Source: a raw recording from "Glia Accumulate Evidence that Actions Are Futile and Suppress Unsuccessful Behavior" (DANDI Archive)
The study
The authors image calcium across the brain of paralysed larval zebrafish swimming fictively in virtual reality. Tail electrodes record swim commands while a forward-drifting grating prompts swimming. In closed loop each swim moves the grating backward; in open loop this feedback is withheld. The study asks how the brain detects that actions are failing and switches between active and passive behaviour.

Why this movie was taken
It is one of many recordings of neurons, radial astrocytes or both; this one shows neurons only (GCaMP6f, brighter with more calcium) in 7-day-old larva 20170113-4. The excerpt was placed around a randomly chosen stop in swimming during open loop, so it may be uneventful. Light-sheet view from above, forebrain left, hindbrain right. Left panel: fluorescence. Right panel: dF/F against each pixel's 20th percentile in this clip, black 0 to white +75%. Each frame averages 4 mid-depth planes of 29, binned 4x4, so depth and fine detail are lost; motion and bleaching are uncorrected. 150 frames, about 0.37 s apart, 0 to 54.59 s; scale not recorded. Closed loop 0 to 2.0 s and 38.7 to 54.6 s; open loop, grating drifting forward, 2.0 to 38.7 s. Electrode-recorded swimming: 11 bouts 14.6 to 24.4 s (strongest 21.4 s), 3 bouts 42.7 to 52.4 s.

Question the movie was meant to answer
Does neuronal calcium change, where and when, in relation to visual feedback and to swimming starting or stopping?

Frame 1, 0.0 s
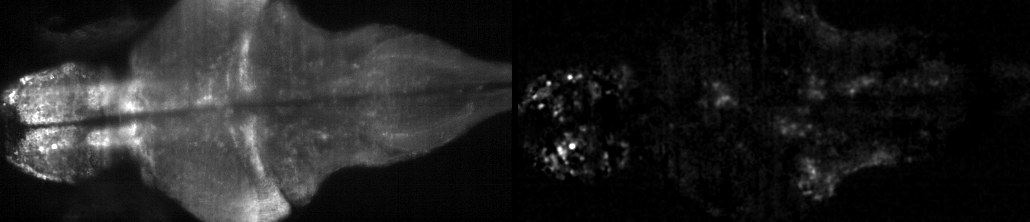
Neurons across the brain of this larval zebrafish turn vision into swimming. Motion signals from the retina reach the pretectum and tectum in the broad midbrain, and from other work we know that forward drift drives midbrain and hindbrain premotor cells, which command the spinal cord. The cerebellum and hindbrain also compare each swim with the visual slip it should produce. The fish is paralysed, so its motor nerves still carry swim commands but only the computer can move the scene. Withholding that feedback makes swimming futile, and the experiment asks which neurons follow the drift, the effort and the giving up. GCaMP6f reports their calcium, which lags and outlasts spiking.

The fish is now in closed loop, with no swimming recorded until 14.6 s. Its brain is quiet but not silent: scattered telencephalic cells are active on both sides, probably as ongoing spontaneous firing, while most of the tectum stays near baseline. Small groups near the midbrain midline and in the anterior hindbrain are modestly raised, as is one lateral hindbrain edge more than the other. These may be tonic activity or calcium left from events before the clip. The caudal hindbrain, nearest the spinal cord, is only faintly active, which fits the absence of swim commands.

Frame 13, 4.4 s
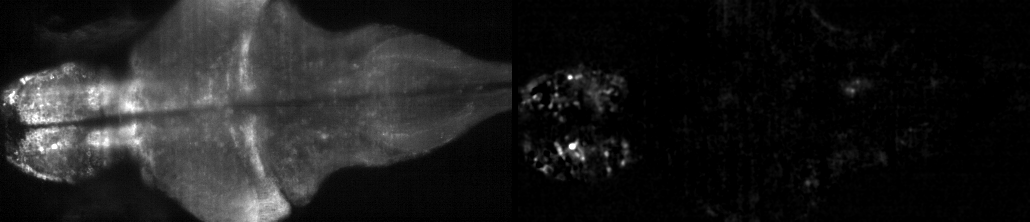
The midbrain and hindbrain are settling into a quieter state. The groups near the midbrain midline and in the anterior hindbrain lose their calcium signal gradually and are nearly at baseline by 4.4 s, which favours activity left from before the clip over steady tonic firing. The clip cannot show whether an earlier swim caused it. One small paramedian hindbrain group fades more slowly and is still at about half its starting level.

The lateral hindbrain behaves differently. Its two sides wax and wane together every second or so, by up to about 12%, while their neighbours simply decay. Such matched, mirror-image fluctuation points to a paired population with shared rhythm. In other work, lateral medulla neurons that oppose swimming are spontaneously oscillatory (PMC12889612), and these are probably the same.

The decline begins before feedback is withheld at 2.0 s, and no new activity clearly follows the switch. That makes sense: without swimming there is no feedback to lose, so the fish has no failed action to detect. Tectal and hindbrain neurons show no obvious added response to the drift in these planes, while scattered telencephalic cells stay active on both sides, apparently independent of swimming.

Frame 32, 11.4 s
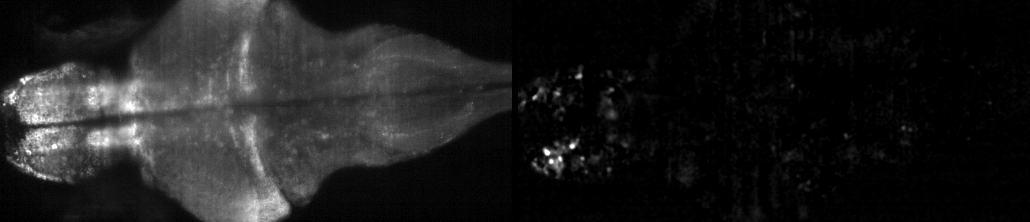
The forebrain keeps changing on its own schedule while the fish stays passive under more than nine seconds of uncorrected drift. In the rostral telencephalon of one hemisphere, neurons become active together from about 8 s. Their diffuse signal peaks near 9.2 s, then narrows to a few bright cells, as if a brief burst of local network activity, probably including neuropil, left some neurons firing. One neighbouring cell stays bright throughout, while caudal telencephalic cells on that side fade. The opposite hemisphere's caudal patch lasts longer before weakening. This turnover, uneven between the sides, looks more like spontaneous local activity than a shared response to the grating, though one clip cannot exclude a visual influence.

The paramedian hindbrain group fades to baseline by about 9 s. The lateral hindbrain pair keeps fluctuating in step on both sides, with no lasting rise or fall. If these cells do restrain swimming, their rhythm continues at rest. The tectum and the rest of the hindbrain show only weak, fleeting changes, with no build-up toward swimming visible in these planes.

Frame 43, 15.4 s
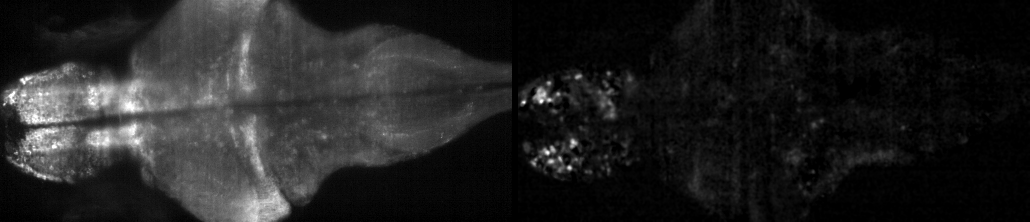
The fish begins to swim at 14.6 s, after more than twelve seconds of uncorrected drift, and its output pathway answers at once. By 14.7 s calcium rises along both sides of the caudal hindbrain toward the spinal cord, reaching about 8% at 15.0 s and dipping to 2-3% by 15.4 s, as a first short command should. Paramedian and anterior hindbrain cells and the midline midbrain start a slower climb at about 15 s, so premotor recruitment is only beginning, with GCaMP6f lagging the spikes.

The paired lateral hindbrain patches keep fluctuating together, as they did at 12.1 and 13.9 s before any swim, so their activity is not a swim command.

The telencephalon changes more. The rostral cluster opposite the earlier burst brightens from about 12 s, is strongest near 14.7 s, then weakens, while a diffuse caudal patch on the same side returns from 14.7 s. The first hemisphere's bright cells dim. The rostral cluster leads swimming by over two seconds; given similar earlier turnover, it is probably spontaneous rather than a swim trigger, whereas the caudal patch could be swim-related.

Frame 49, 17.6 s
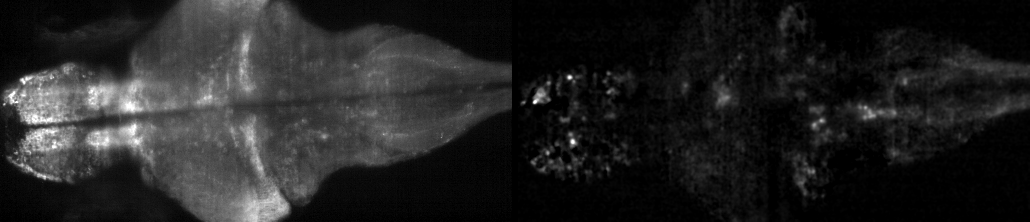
The swim circuit is now clearly engaged, with calcium building in particular midbrain and hindbrain groups as the fish keeps issuing swim commands that move nothing. A paramedian hindbrain column strengthens fastest, reaching 29% by 17.6 s, mainly on one side of the midline. The midline midbrain and an anterior hindbrain cluster climb alongside it to about 15%, and lateral groups just behind the tectum rise on both sides. The caudal bands leading to the spinal cord rise in pulses, at 15.8 s, around 16.5 to 17.2 s and most strongly at 17.6 s, probably in descending axons and neuropil. The gradual climb fits calcium summing over repeated bouts, and its focal pattern makes tissue movement a poor explanation. Motor command, effort or drift-related drive cannot yet be separated.

Similar midbrain and anterior hindbrain groups were fading as the clip began, so that was plausibly residue from earlier swimming. The lateral hindbrain patches fall on both sides when the bands rise, at 15.8 and 17.6 s, and recover in between. These cells are probably inhibited during commands or withdraw inhibition to permit them. The caudal telencephalic patch dims despite continued swimming.

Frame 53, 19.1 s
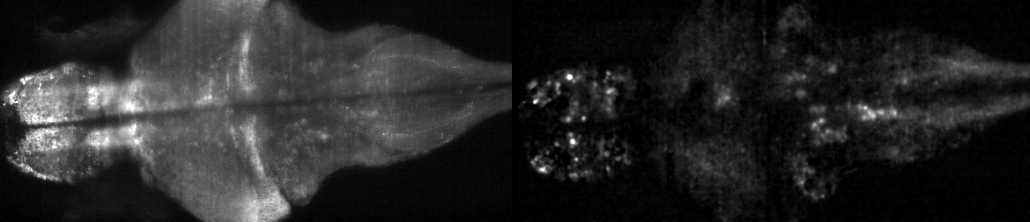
The swim circuit strengthens within the same regions rather than spreading to new ones, as the fish keeps sending swim commands without feedback. Neurons in the paramedian hindbrain column climb to about 40% by 18.3 s, still mainly on one side, and their calcium stays high between frames. The anterior hindbrain cluster and the lateral group behind the tectum also gain active cells on that side, while the midbrain group near the midline stays about level. This persistence fits repeated or sustained firing, with GCaMP6f bridging the gaps between bouts.

The caudal hindbrain bands pulse instead: they dip at 18.0 s, rise at 18.3 s, dip at 18.7 s and return by 19.1 s. Each swing is several times larger than at rest, so descending axons and neuropil are probably following individual bouts. The lateral hindbrain patches swing the opposite way on both sides, up at 18.0 and 18.7 s and down at 18.3 s. A population that falls silent with each command would behave like this.

In the telencephalon, one rostral cluster fades by 18.7 s while caudal cells on the same side brighten from 18.3 s. This turnover during continued swimming again suggests largely independent forebrain activity.

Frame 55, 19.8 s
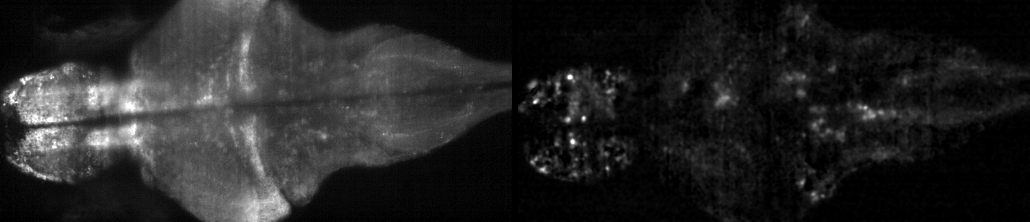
The fish appears to be in a lull between swim bouts: the caudal hindbrain loses its diffuse calcium while focal midbrain and hindbrain groups stay active. The bands leading toward the spinal cord fade on both sides, slightly at 19.4 s and by about half at 19.8 s. This looks like calcium clearing from descending axons and neuropil after a bout. The lateral hindbrain patches rise a little on both sides as the bands fall, the same opposition seen at earlier dips, which supports a pause in the command over tissue movement. Individual bout times are not given here, so the lull is an inference.

The paramedian hindbrain column and anterior hindbrain cluster lose only about a quarter of their signal, and the midbrain group near the midline holds, with a small neighbouring spot joining it from 19.4 s. Their cells probably fire longer or clear calcium more slowly, so they could carry a drive that outlasts single bouts. The lateral group behind the tectum weakens in part. Telencephalic cells remain active without a matching fall.

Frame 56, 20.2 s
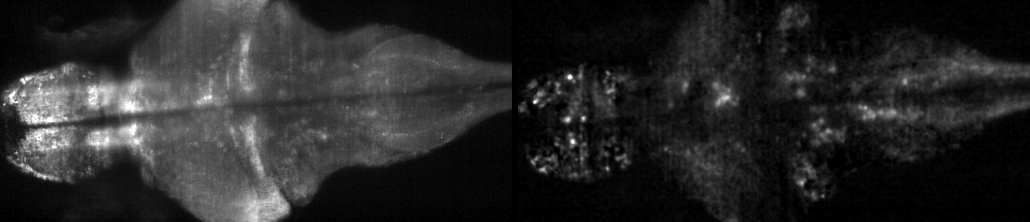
The fish has probably issued another swim command, ending the lull inferred at 19.8 s. Calcium more than doubles within one frame in the bands on both sides of the caudal hindbrain, extending to the spinal cord entrance, whereas its loss took two. A fast rise after a slower fall is what GCaMP6f gives when descending axons and neuropil fire in a burst. The lateral hindbrain patches fall on both sides in the same frame, as they did at earlier band rises. Opposite changes in neighbouring regions point to neural activity rather than movement, though no bout time is given here to confirm it.

The midbrain group near the midline jumps from about 17 to 26%, while the paramedian hindbrain column changes little. The lateral groups behind the tectum recover on both sides. The column probably bridges the gap between bouts while the caudal hindbrain follows each one, as expected if sustained drive feeds pulsed motor output, though the order of cause is not shown.

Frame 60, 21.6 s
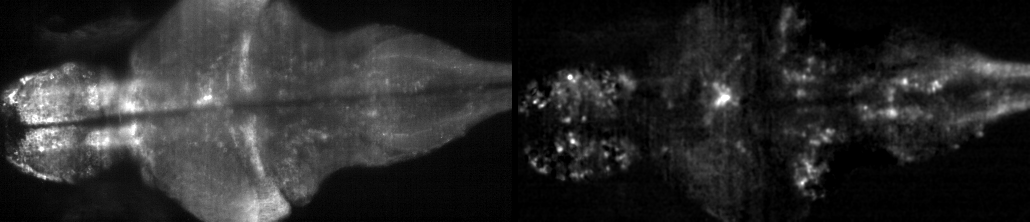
The swim circuit is recruiting more neurons as the fish approaches its strongest bout, at 21.4 s. Calcium in the caudal hindbrain bands climbs on both sides to about 50% by 20.5 s, then stays high to the spinal cord entrance without the earlier dips. This rise precedes the strongest bout, so it probably reflects an earlier command or mounting drive. With GCaMP6f's lag, 21.6 s is too soon to show that bout's full effect.

A compact paramedian hindbrain cluster on the previously weaker side brightens from 20.5 s, while the original column loses about a fifth of its signal, so activity becomes more two-sided. These are probably premotor cells, though their identity is unknown. The midbrain group near the midline climbs steadily, from 26 to 38%, and the lateral groups behind the tectum keep rising.

The lateral hindbrain falls below baseline on both sides at 20.5 s and, for the first time, stays down. The same patches dipped at each earlier band rise, so they are probably held silent while the command is continuous. In other work, lateral medulla neurons fall as swim vigour rises and suppress swimming (PMC12889612, PMC12265949), so their silence would release the swim circuit.

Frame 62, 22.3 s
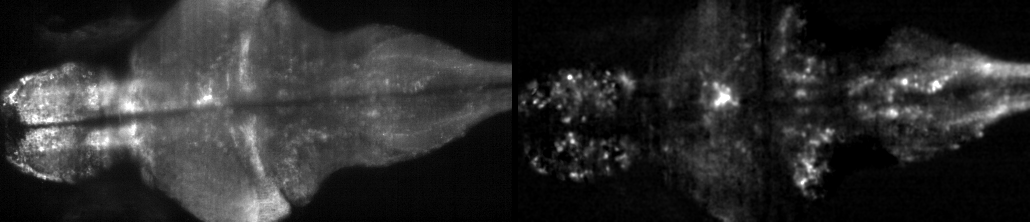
The hindbrain output pathway is now showing what is probably the calcium response to the strongest bout at 21.4 s. Activity in the caudal bands climbs on both sides at 22.0 and 22.3 s, from about 55 to 60% up to 70 to 80%, most sharply where each band narrows into the spinal cord. This is what descending axons and neuropil should show as GCaMP6f sums a dense volley of spikes, though a further bout could add to it.

The compact paramedian hindbrain cluster brightens in step, and a few cells just behind it join as a short chain, so recruitment is still growing. The midbrain group near the midline and the lateral groups behind the tectum also keep climbing, more slowly, while the original paramedian column and the anterior hindbrain cluster on its side are level. The midbrain is therefore still gaining drive or summing calcium over bouts rather than sitting at a ceiling.

The lateral hindbrain stays below baseline on both sides, as expected of cells opposed to the command. Telencephalic cells show no matching change, again suggesting independence from swim vigour.

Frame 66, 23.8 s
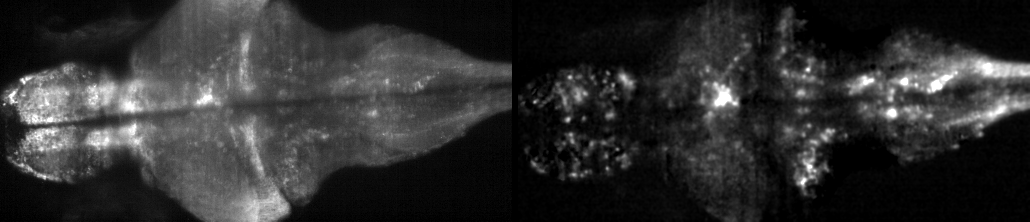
The hindbrain swim circuit is still gaining activity shortly before the last recorded bout at 24.4 s, with no sign yet of winding down. Paramedian cells on both sides of the midline brighten, most clearly from 23.1 s: the compact cluster and the chain behind it merge into one active strip, a compact group across the midline strengthens, and a more rostral streak of cells doubles its signal by 23.8 s. The midline midbrain climbs with them, from 43 to 54%. Because calcium keeps rising more than two seconds after the strongest bout, these neurons are probably still firing, through further bouts or sustained drive, rather than showing only slow GCaMP6f decay. The caudal bands also strengthen, as expected if commands continue to the spinal cord.

This build-up could be motor drive or a tally of failed attempts. In other work, noradrenergic hindbrain neurons signal such failure and, through radial astrocytes, activate lateral medulla neurons that suppress swimming (PMC12265949). The noradrenergic cells cannot be identified here. The lateral hindbrain patches, the likely counterpart of the suppressor, are at their lowest level, so no brake is yet visible.

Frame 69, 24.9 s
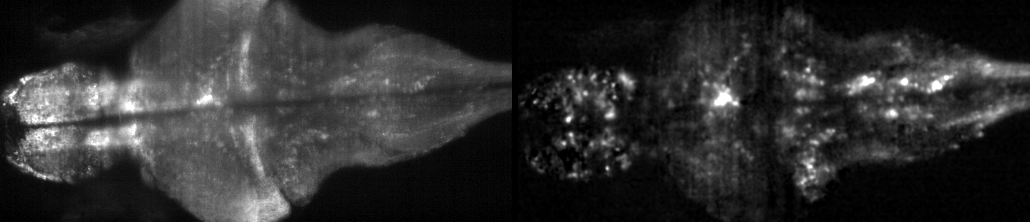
The fish has just made its last swim of this series, at 24.4 s, and the swim circuit tips over as a whole. Calcium in the caudal bands holds through 24.5 s with no clear extra rise from that bout, then drops by more than a third at 24.9 s. The midline midbrain and the paramedian strip peak at about 24.5 s and begin to fall in the same frame, though by a smaller share, so drive is withdrawn upstream and downstream together within the frame time. Descending axons and neuropil probably clear calcium fastest.

The lateral hindbrain does the opposite. After about four seconds mostly below baseline it returns to near zero from 24.2 s, then jumps at 24.9 s to 12% on one side and 17% on the other. Brightening in place on both sides as swimming stops fits the swim-suppressing lateral medulla known from other work, where its sustained activity accompanies motor inhibition (PMC12265949). The jump follows the last bout, so it could help end swimming, or be released when the command ends; its order is too close to tell.

Telencephalic cells near the midline brighten from 24.2 s, before the last bout, continuing their separate turnover.

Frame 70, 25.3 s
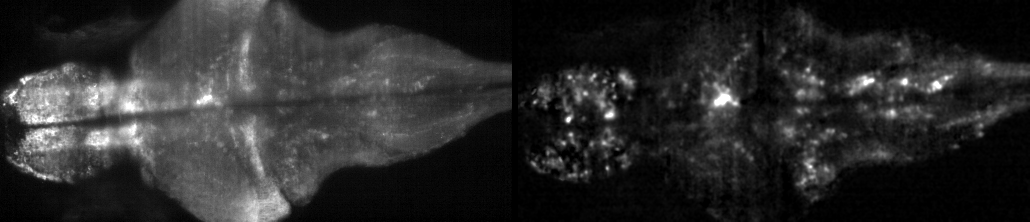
The hindbrain output pathway keeps falling silent after the last swim at 24.4 s. Calcium in the caudal bands drops for a second frame, to little more than a third of its peak, with no rebound. Because no further bout is recorded until 42.7 s, this is probably the true end of descending volleys rather than another lull, with GCaMP6f clearing from axons and neuropil. The lateral hindbrain stays raised on both sides, at about 13 to 17%, so its rise at 24.9 s was a lasting change of state rather than a flicker, as expected of neurons that hold the fish passive.

Cell groups fade less than the bands. The paramedian strip has lost about half its signal and shrinks around its brightest cells, while two small cells at the lateral edge of the caudal hindbrain have lost about a quarter to a third. The midbrain group near the midline has lost about a fifth. Its neurons may still be firing, more weakly, or their calcium may be clearing slowly from a high level; one frame cannot separate these.

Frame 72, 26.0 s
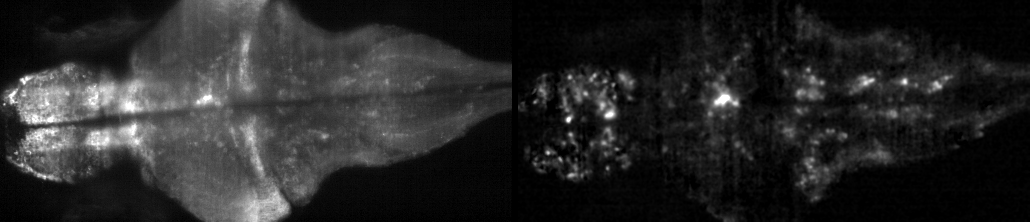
The swim circuit is running down, and the decline now reaches the hindbrain cells that outlasted the last command. The paramedian strip dims over two successive frames while its cells keep their places and pattern, and the caudal bands sink almost to background at the spinal cord entrance. A smooth fade in place is what GCaMP6f gives when firing has dropped and calcium is being cleared, so these neurons probably follow swim drive rather than the drift, which continues unchanged. The two small lateral cells fade too.

The midbrain group near the midline and the anterior hindbrain fall more slowly, the midbrain keeping about two-thirds of its peak, so the shutdown is uneven. The same drift left the midbrain quiet before swimming, so drift alone is unlikely to sustain it; decaying firing or slow clearance fits better. The lateral hindbrain peaks near 20% on both sides at 25.6 s and stays at 13 to 17% afterwards. It remains active while the swim circuit empties, which fits an inhibitory hold on swimming. Telencephalic activity continues with no matching decline.

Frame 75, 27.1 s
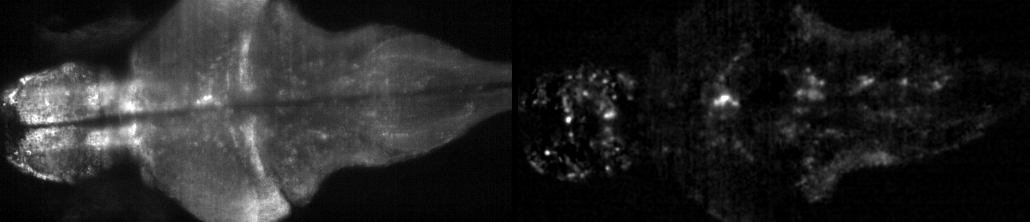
The hindbrain swim circuit keeps running down, as calcium clears steadily from the paramedian cells with no new command to replenish it. The strip has split back into separate groups that dim in place. Its compact caudal clusters fade more than the rostral streak, and the weaker group across the midline is down to about a sixth of its peak by 27.1 s. Small cells at the lateral edge fade gradually as well. Different rates probably reflect different calcium loads or some residual firing.

The midbrain group near the midline is still the brightest part of the circuit but has fallen to just under half its peak, and the anterior hindbrain cluster to about half or less. That is several times slower than the caudal bands, so midbrain firing probably tapers rather than stopping with the command, though slow clearance remains possible. The lateral hindbrain stays raised on both sides, rising again to about 20% at 26.4 s. Its persistence through a quiet motor pathway again fits a population that holds swimming off.

The telencephalon no longer holds steady: diffuse signal drops in one hemisphere at 26.4 s, sparing a few cells, while most bright cells keep their activity.

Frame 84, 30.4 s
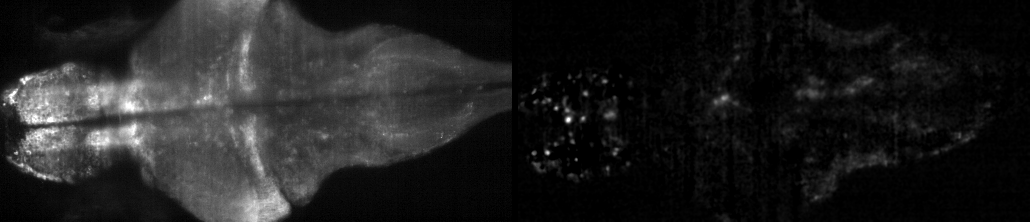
The midbrain group near the midline is now winding down too, about six seconds after the last swim, so the circuit is approaching its pre-swim quiet while the drift continues. Its cells dim gradually in place, with no rebound, to less than a fifth of their peak. That is slow beside the caudal bands, so firing probably tapers off, though a high calcium load could prolong the decay. The anterior hindbrain cluster fades alongside it, and the caudal paramedian groups are nearly at baseline by 30.4 s, leaving a faint rostral streak.

The same midbrain and anterior hindbrain groups faded at the start of the clip, which supports reading that as the tail of earlier swimming.

The lateral hindbrain is the exception. On both sides it has stayed mostly 10 to 20% above baseline since 24.9 s and is only slowly weakening, while the fish makes no swim. In other work, astroglia drive GABAergic lateral medulla neurons that keep futile swimming suppressed (PMC12265949). These patches are in the right place and have the right timing to be that brake, but their cell type and effect are not shown, and astrocytes are unlabelled.

Telencephalic neuropil signal also wanes by 29.3 s, leaving scattered active cells.

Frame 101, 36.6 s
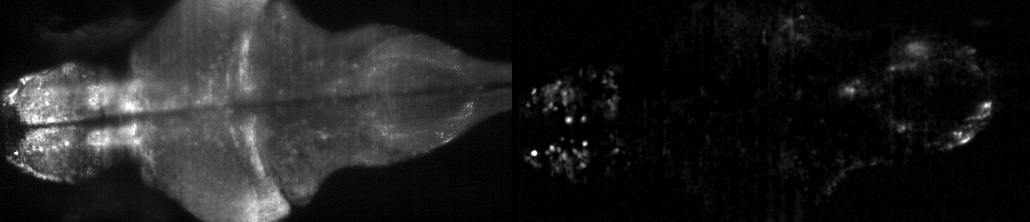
The swim circuit has almost returned to quiet, and the lateral hindbrain activity that accompanied the stop is fading as well. The midbrain group near the midline reaches baseline by about 33.7 s, nine seconds after the last bout, and the anterior hindbrain cluster fades too, so the continuing drift does not sustain either. The rostral paramedian streak narrows to one compact group that stays active to 36.6 s. The paired lateral patches flare together to 18% at 31.9 s, then decline while fluctuating in step, to about 3% by 36.6 s. If they are the swim-suppressing lateral medulla, their strongest hold is over, yet the fish stays passive, so weak drive or suppression elsewhere may now suffice.

Cells along one caudal-lateral hindbrain edge brighten from about 31.9 s and stay up, and a diffuse patch on the opposite side joins by 36.6 s. This rise comes too late to have caused the stop; it could be unrelated, and slow tissue drift could contribute at the edge.

Both rostral telencephalic hemispheres burst together at 31.5 to 32.6 s, then collapse to scattered cells by 33.7 s; weaker diffuse activity returns by 35.5 s. With no swim or feedback change, this is probably spontaneous, though shared input could coordinate the sides.

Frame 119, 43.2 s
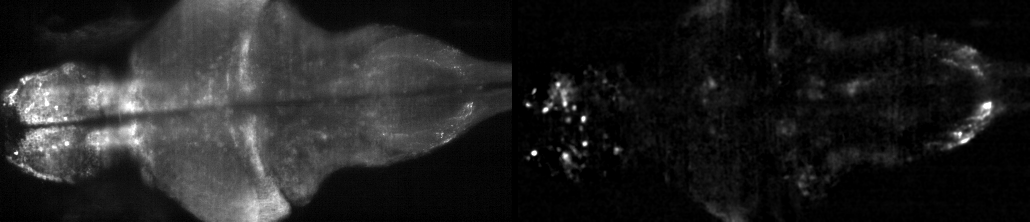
The fish starts swimming again at 42.7 s, four seconds after feedback returns, and its output pathway gives a small, prompt response. The caudal bands rise on both sides to about 12% at 42.9 and 43.2 s, and a small midbrain group near the midline appears by 43.2 s. The lateral hindbrain is near baseline at 42.9 s, between higher values before and after, the same opposition to the command seen in open loop. The rostral paramedian streak and the bands had begun to rise slightly by 42.1 s, before the recorded bout, possibly preparatory activity.

The switch at 38.7 s evokes no clear response, as expected when no swim generates feedback. The diffuse lateral patch and rostral paramedian group dim by 38.8 s, too soon to be an effect of the switch, and a weak paramedian band on the other side appears at 37.7 s, also before it.

The caudal-lateral hindbrain edges strengthen on both sides until about 42 to 43 s. Their slow climb, indifferent to feedback, could be tonic firing or gradual tissue drift. Telencephalic turnover continues independently.

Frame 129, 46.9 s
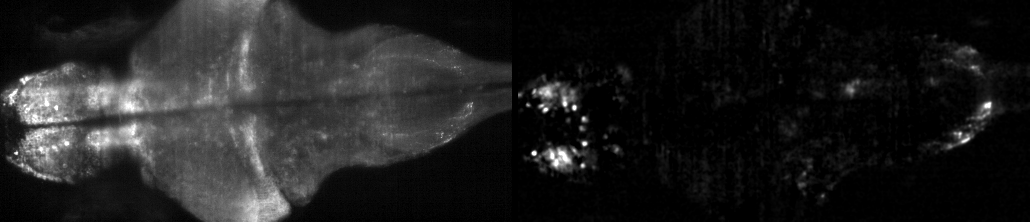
The swim circuit makes only a brief, weak response to the 42.7 s bout. The caudal bands are back to 3 to 5% by 43.6 s, after roughly two frames at about 12%, an eighth of their open-loop peak. The rostral paramedian hindbrain streak resolves into two small groups at 44.0 s, then fades to one compact group by 46.9 s, and the midline midbrain is back near baseline by 44.3 s. Few bouts mean little calcium to sum. Restored feedback may also reduce the drive to keep swimming, but weaker or sparser commands alone could explain the contrast with open loop. The lateral hindbrain rises on both sides to 11 to 15% by 43.6 s, just as the bands fall, and mostly stays up to about 45 s before fluctuating. It therefore rebounds after a bout that did receive feedback, so such a rise is not specific to failure and may help space bouts.

The telencephalon shows the larger event. Rostral neurons in both hemispheres become active together from 45.8 s and strengthen to 46.9 s, with diffuse signal, probably neuropil, spreading around bright cells, while cells near the midline stay steady. A similar two-sided burst occurred at 31.5 s in open loop without swimming, so this one is probably spontaneous network activity shared across the sides, although a delayed effect of the recent swim cannot be excluded.

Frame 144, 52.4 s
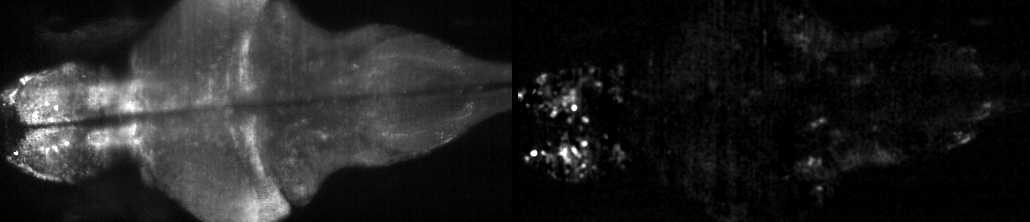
The swim circuit answers the sparse closed-loop commands with single, short pulses. At 47.7 s calcium jumps in the caudal bands on both sides, to 12 to 15%, and the midline midbrain rises to about 8% while the lateral hindbrain drops to baseline on both sides; by 48.4 s the bands have faded and the lateral hindbrain has rebounded to 8 to 13%. This is the pattern of one bout, probably the second of the three recorded here, though its time is not given. The rostral paramedian hindbrain group fades by about 51 s, while a small anterior hindbrain group nearer the midbrain appears around 48.7 s and strengthens.

At 52.4 s, as the last bout is recorded, the groups behind the tectum and the lateral hindbrain brighten on both sides. It is early for a calcium response, and here the lateral hindbrain does not fall with the command, so the opposition is not invariable.

The caudal-lateral hindbrain edges fade gradually from about 48 s. Their slow rise and fall span both feedback conditions and do not track the switch, so their cause remains unclear.

The telencephalic burst breaks up unevenly. Diffuse signal, probably neuropil, thins by 49.8 s in one hemisphere but lasts longer in the other, while several bright cells stay active. Their outlasting the burst probably reflects local, spontaneous firing.

